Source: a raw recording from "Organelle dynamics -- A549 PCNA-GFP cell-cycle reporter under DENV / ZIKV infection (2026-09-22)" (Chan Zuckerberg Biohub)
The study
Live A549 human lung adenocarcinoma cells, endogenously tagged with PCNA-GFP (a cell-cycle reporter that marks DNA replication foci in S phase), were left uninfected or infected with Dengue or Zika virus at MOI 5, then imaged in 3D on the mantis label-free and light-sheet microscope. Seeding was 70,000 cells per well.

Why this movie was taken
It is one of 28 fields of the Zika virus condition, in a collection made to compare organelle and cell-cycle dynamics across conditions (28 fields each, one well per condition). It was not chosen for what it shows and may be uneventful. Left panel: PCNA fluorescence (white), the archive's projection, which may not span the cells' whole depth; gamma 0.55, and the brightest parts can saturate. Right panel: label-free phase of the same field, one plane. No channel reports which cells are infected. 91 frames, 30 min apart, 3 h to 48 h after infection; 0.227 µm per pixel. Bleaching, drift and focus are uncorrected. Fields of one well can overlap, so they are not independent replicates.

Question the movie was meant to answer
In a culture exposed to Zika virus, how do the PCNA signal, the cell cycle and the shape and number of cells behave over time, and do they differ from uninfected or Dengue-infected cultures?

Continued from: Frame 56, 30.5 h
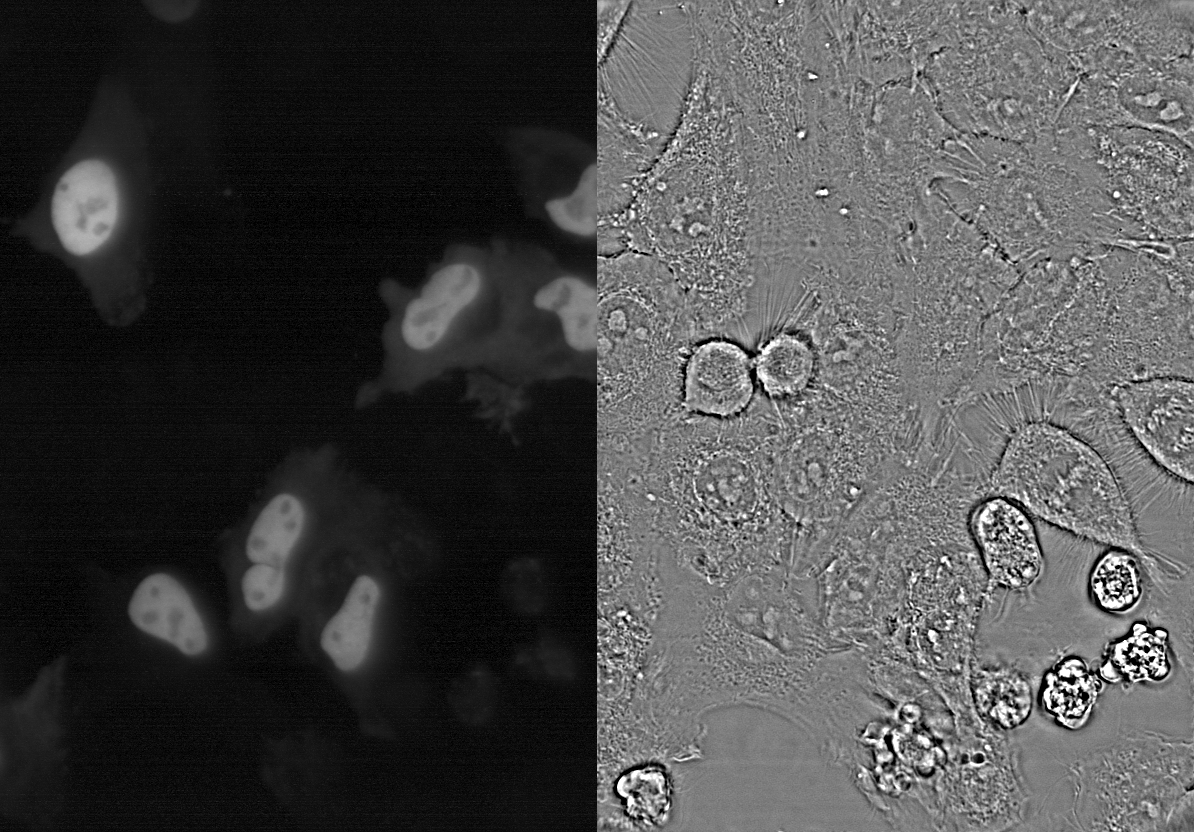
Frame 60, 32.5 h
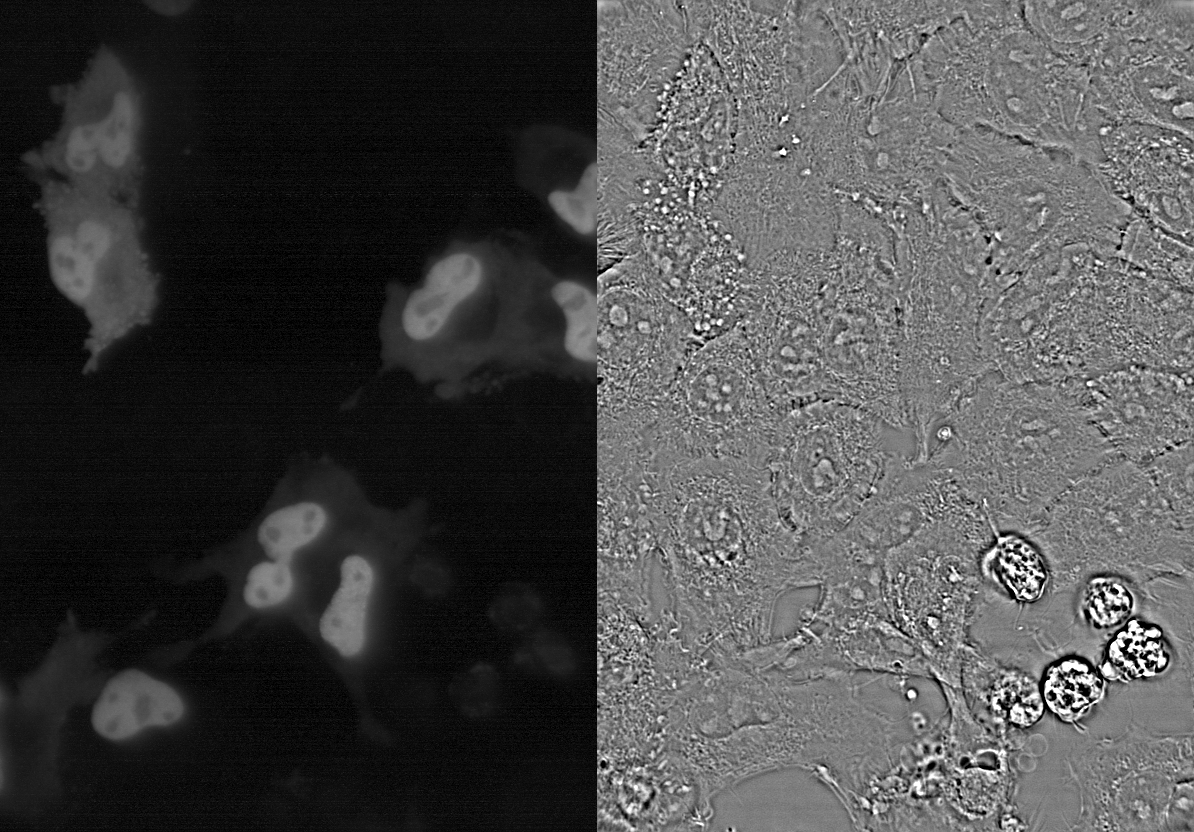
The tailed cell leaves G2 and divides. At 31.0 h it has drawn into a spindle shape with PCNA throughout and no nucleolar gaps, consistent with an open nuclear envelope. By 31.5 h it is two blebbed spheres, and by 32.0 h both daughters are flattening as nuclei concentrate PCNA again around nucleolar gaps. G2 lasted about 2 to 2.5 h, and the whole cycle since its own birth about 21.5 h. Both new nuclei look lobed by 32.5 h, as after the oval nucleus's division.

The unlabelled round pair flattens by 31.0 h, and the two contracted cells beside the corpses give way to spread cells, so mitosis or recovery is likelier than death. No new corpse is clear. The crescent-edged cell breaks down into debris, while the dying cell at the far margin swells a large smooth bleb by 31.5 h, probably through loss of membrane or osmotic control. The bridged daughter's lobes part again, so their approach was temporary.

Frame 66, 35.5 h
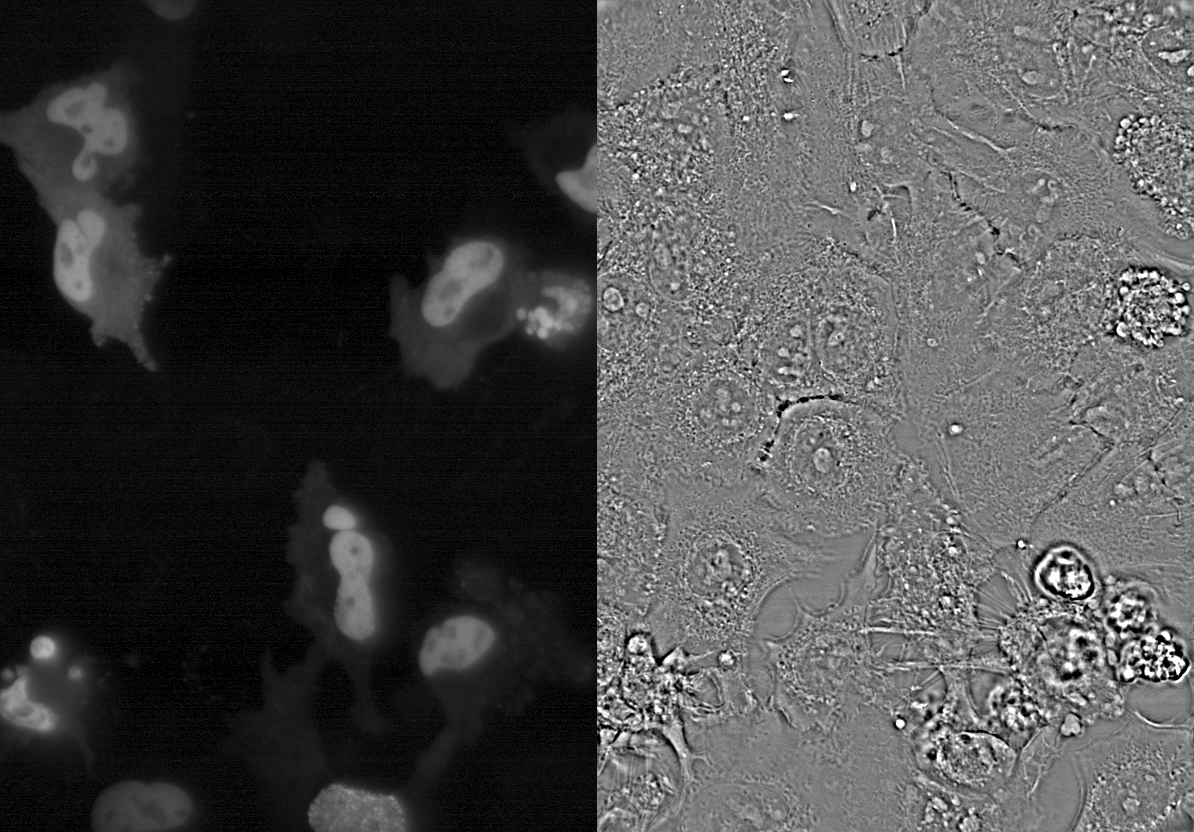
Death now reaches PCNA-labelled cells and is no longer confined to the earlier cluster. One labelled cell, in view at the field edge from 33.0 h, has its nucleus squeezed into a crescent beside a PCNA-poor space of roughly 13 by 17 µm. Phase shows granular contents there rather than a clear lumen, so packed organelles fit at least as well as a vacuole. At 35.0 h its PCNA breaks into bright lumps, and by 35.5 h the cell is a spiky, contracted remnant, as expected of nuclear fragmentation. Zika gathers ER beside the nucleus into compartments of 50 to 300 µm² in other cells (PMC10754076), so this is suggestive but does not prove infection. A second labelled cell, with smooth nuclear PCNA until 35.0 h, becomes a blebbed cluster of bright lumps by 35.5 h. Apoptosis fits better than mitosis, which left PCNA diffuse here.

The bridged nucleus's lobes lie on either side of the notched one at 35.0 h; by 35.5 h the bridged nucleus has slid past it as a folded oval among the corpses. The notched nucleus keeps its cell's trailing process but now has a small separate cap of unclear origin. A speckled nucleus entering view from 34.5 h is probably replicating, so S phase continues.

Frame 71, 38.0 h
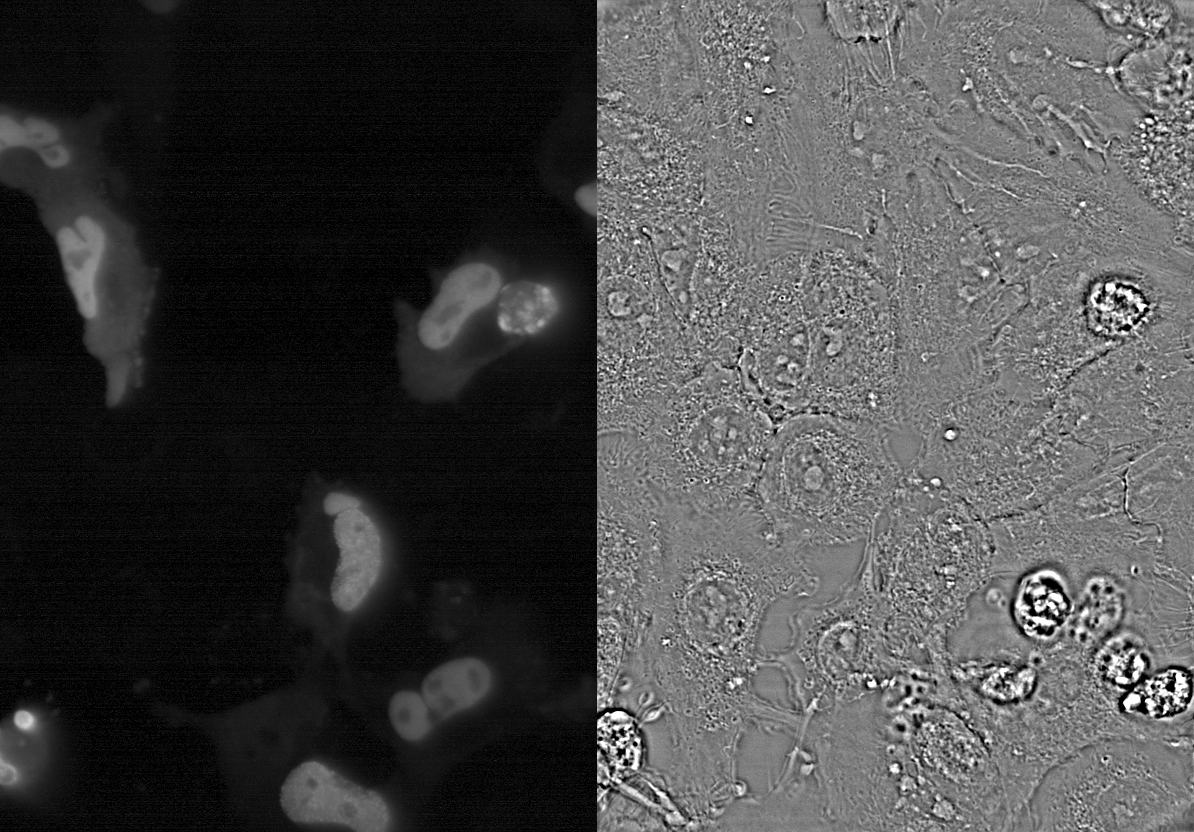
Clamps probably load again in a nucleus that had already been through S phase, while replication finishes in another. The capped nucleus is the notched one, followed since 3 h. Smooth from about 29.5 h, it becomes weakly mottled again from 36.0 h and most clearly at 38.0 h, at about a third of its first S-phase contrast, with no mitosis in between. DNA repair, resumed or repeated replication, or early chromatin damage could explain this; normal S entry from G1 cannot. A PCNA-poor zone also becomes clearer beside this nucleus by 37.5 h.

The speckled nucleus loses its rim and interior foci over about 2 h and is smooth around nucleolar gaps by 38.0 h, so it has probably entered G2. The oval nucleus near the corpses unfolds a second lobe from 36.0 h with smooth PCNA, as expected of the bridged nucleus, so the bridge held.

The blebbed labelled cell compacts into a sphere of bright PCNA lumps and never respreads, supporting apoptosis; the edge remnant also stays collapsed. Refractile debris at the upper corner from 36.0 h suggests another death. Neighbours retract around the corpses, then largely re-cover the gap by 38.0 h. The link to Zika remains unproven.

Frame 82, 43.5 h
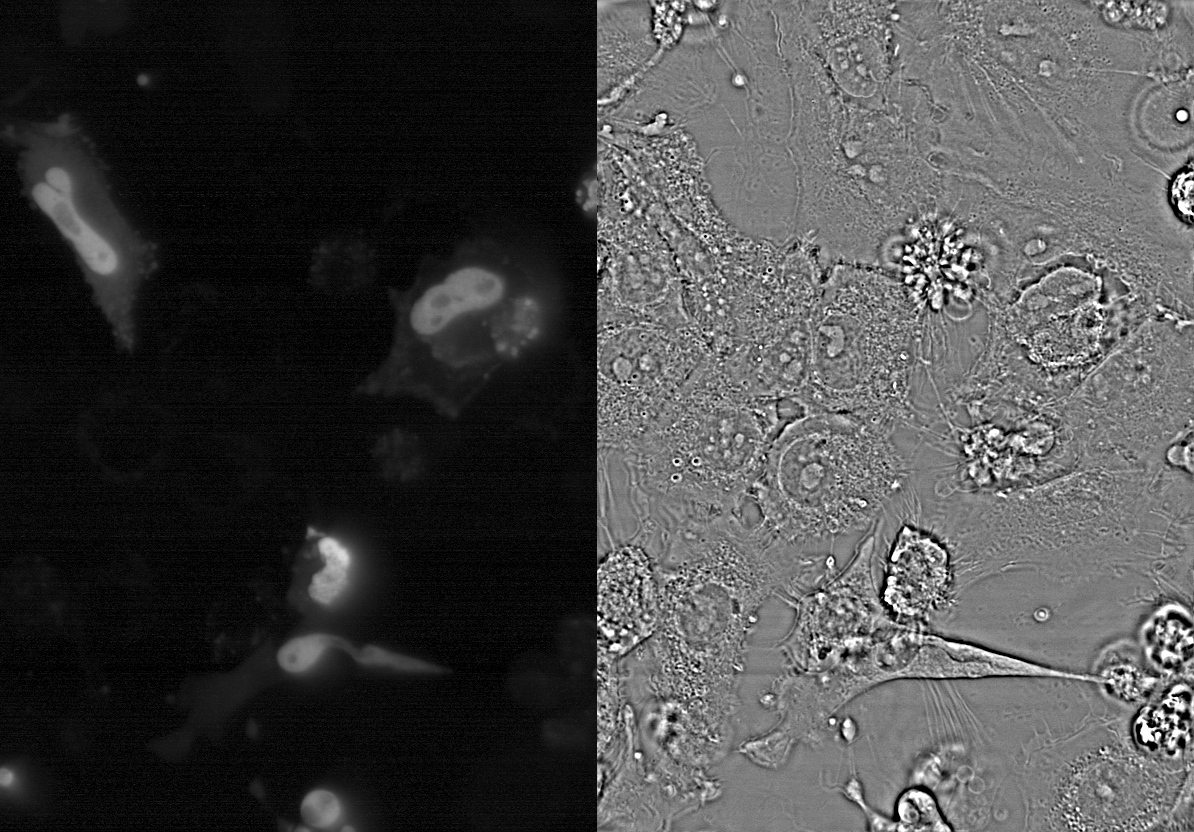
Death spreads to more labelled and unlabelled cells, and bare substrate reopens as cells retract. The capped nucleus keeps its weak PCNA mottling of uncertain cause and bends into a crescent around a PCNA-poor zone of roughly 8 by 20 µm, granular in phase. At 42.5 h its cap fragments, and by 43.5 h the cell has contracted around a compact, bright nucleus. This resembles the earlier edge-cell death; virus-gathered ER fits but is unproven. The upper labelled cell shows a similar zone beside its bending nucleus from 41.5 h.

The G2 nucleus below stays smooth until 41.5 h, then becomes a small bright sphere, probably dying, though mitosis is possible. A labelled cell at the field edge now holds PCNA lumps in a refractile sphere, as in apoptosis. Two unlabelled cells collapse into lasting blebbed clusters at 39.5 and 42.0 h, and a cell at the upper edge pulls into a beaded strand and blebbed mass at 41.0 to 41.5 h.

A round cell with a chromosome band at 38.5 h is two at 39.0 h, so division continues. The bridged nucleus stretches into a thread as its cell tapers toward the corpses. The older lumpy corpse dims abruptly at 39.5 h beside a large, faint bleb, probably lysis, and its lumps then lie against or within its labelled neighbour, perhaps engulfed.

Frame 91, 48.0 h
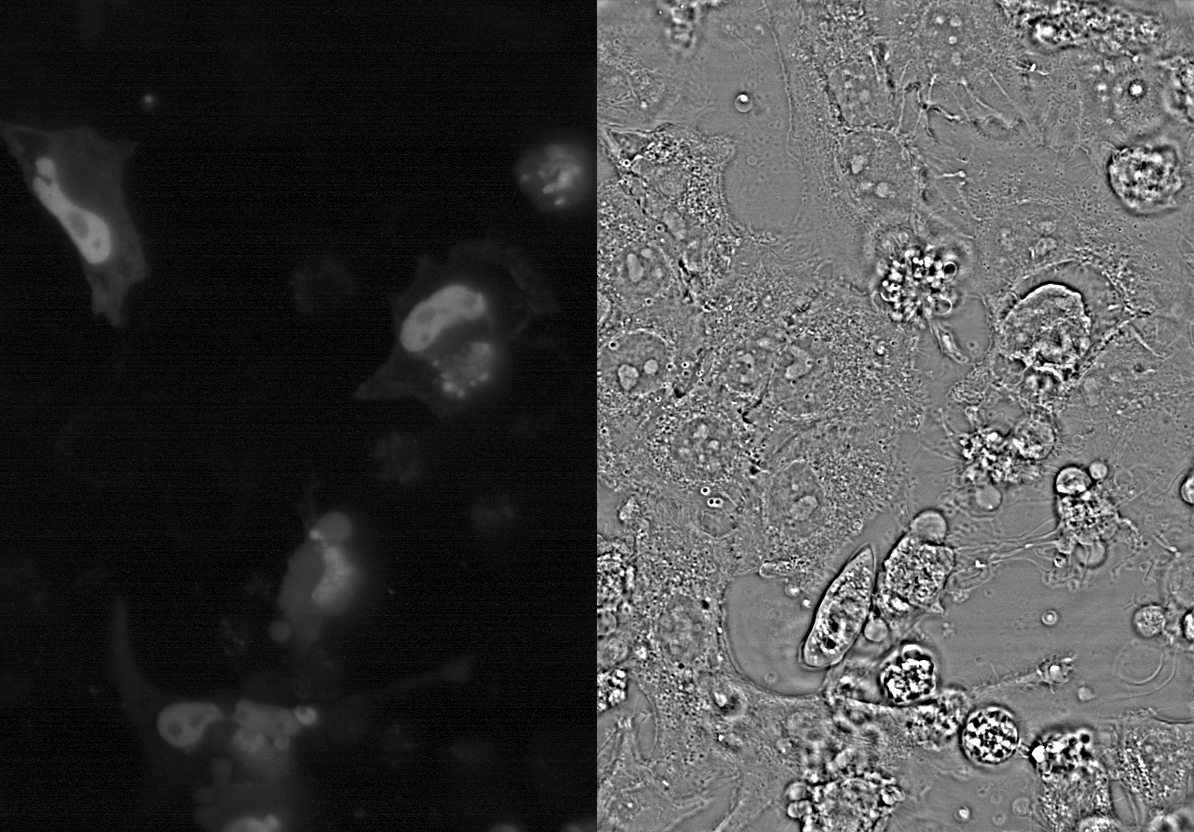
Nuclear containment fails late in the dying capped cell: its compact, bright PCNA nucleus persists until 47.0 h, but by 48.0 h it is dimmer and granular while cytoplasm and swollen blebs fill with PCNA. Nuclear envelope leakage in late apoptosis or secondary necrosis fits.

The former G2 cell dies rather than divides: it swells into a large, dim sphere by 46.0 h and is a blebbed cluster at 48.0 h. The edge cell keeps lumpy PCNA, consistent with apoptosis. The stretched cell recoils from the corpses, and at 44.5 h a small PCNA-bright piece separates from its thinned nuclear lobe, lasting to the end; the lobes round up, and one is irregular by 48.0 h, so the pull probably tore this nucleus.

An unlabelled cell collapses at 44.0 h and later blebs; another shrinks to a spindle, reopening substrate. Yet one near the lower corner is spherical at 46.0 h, furrowed at 47.0 h and two flattening cells at 47.5 h, so it divides. The two upper labelled nuclei stay smooth, with no clear replication foci, and one bends around a compacted granular cell centre as clear space opens at its margin. Death thus increasingly offsets division, compatible with Zika killing, but comparison cultures are needed.

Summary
PCNA clamps load onto DNA as origins fire and are released when replication ends, so nuclear foci mark S phase in these A549 cells. At 3 h, two of seven labelled nuclei were replicating. The culture kept cycling: one nucleus entered S near 7 h, passed from fine foci through a lined rim to coarse clumps, finished by about 19.5 h, and divided by 21 h. A cell born near 9.5 h entered S at 15 h, replicated for about 13 h and divided at 31 h. A third nucleus behaved differently: from 11 to 29.5 h its foci faded and its PCNA halved without late clumps, weak mottling returned by 38 h without mitosis, and the cell died. At mitosis PCNA spread through the whole cell, then daughters blebbed, respread and re-concentrated it in nuclei. Cells sealed a small monolayer hole by 12.5 h.

The first probable corpse appeared at 21.5 h, where a spread cell collapsed in place. Deaths clustered around it by 30.5 h, reached labelled cells by 35.5 h, and left many blebbed or refractile bodies and reopened substrate by 48 h, while divisions continued to about 47 h. Apoptosis fits most deaths; some cells later swelled, and PCNA leaked from one nucleus.

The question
The movie answers this partly. S entry, S completion and mitosis all continued, so there was no general early block. Rounding, blebbing and loss of attached cells rose after 22 h. Three uninfected fields grew confluent and showed no more than a couple of refractile bodies each near 48 h, against about ten here and in a second Zika field of the same well, and about six in one Dengue field. At the times sampled after 38 h, each uninfected field still had labelled nuclei with foci; neither Zika field had clear ones outside dying cells. Late death and loss of S phase thus differ from the uninfected fields, but each condition is one well, fields may overlap, starting density varies and labelled cells are few. No cell's infection is known. A549 cells are reported to undergo apoptosis by 48 h at high Zika dose, yet to resist low doses through RIG-I signalling (PMC7349056).

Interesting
1. Labelled cells formed a PCNA-poor, granular zone that bent the nucleus into a crescent, and two then collapsed (33 to 35.5 h; 37.5 to 43.5 h). This could be ER gathered into a viral replication compartment, which in other cells covers 50 to 300 µm² beside the nucleus (PMC10754076), or vacuolation. Confidence is moderate for the sequence and low for the cause. Test with an ER marker, viral NS3 or dsRNA staining, and caspase inhibitors.

2. Deaths clustered around the first corpses (21.5 to 30.5 h). This could reflect local viral spread, signals from dying cells or local stress. The clustering is clear in this one field, but its cause is unknown. Test with spatial statistics across fields and conditions, an infection reporter, and neutralising antibody added after entry.

3. One nucleus lost its foci and half its PCNA without a late-S pattern (11 to 29.5 h), while a neighbour's signal held. This could be failing replication under viral or ordinary replication stress. Confidence is high for the fading and low for the cause. Test with EdU pulses, a DNA damage marker and many tracked nuclei per condition. By contrast, G2 of about 1 to 1.5 h and lobed daughter nuclei also occur in an uninfected field, so they are probably traits of this line.

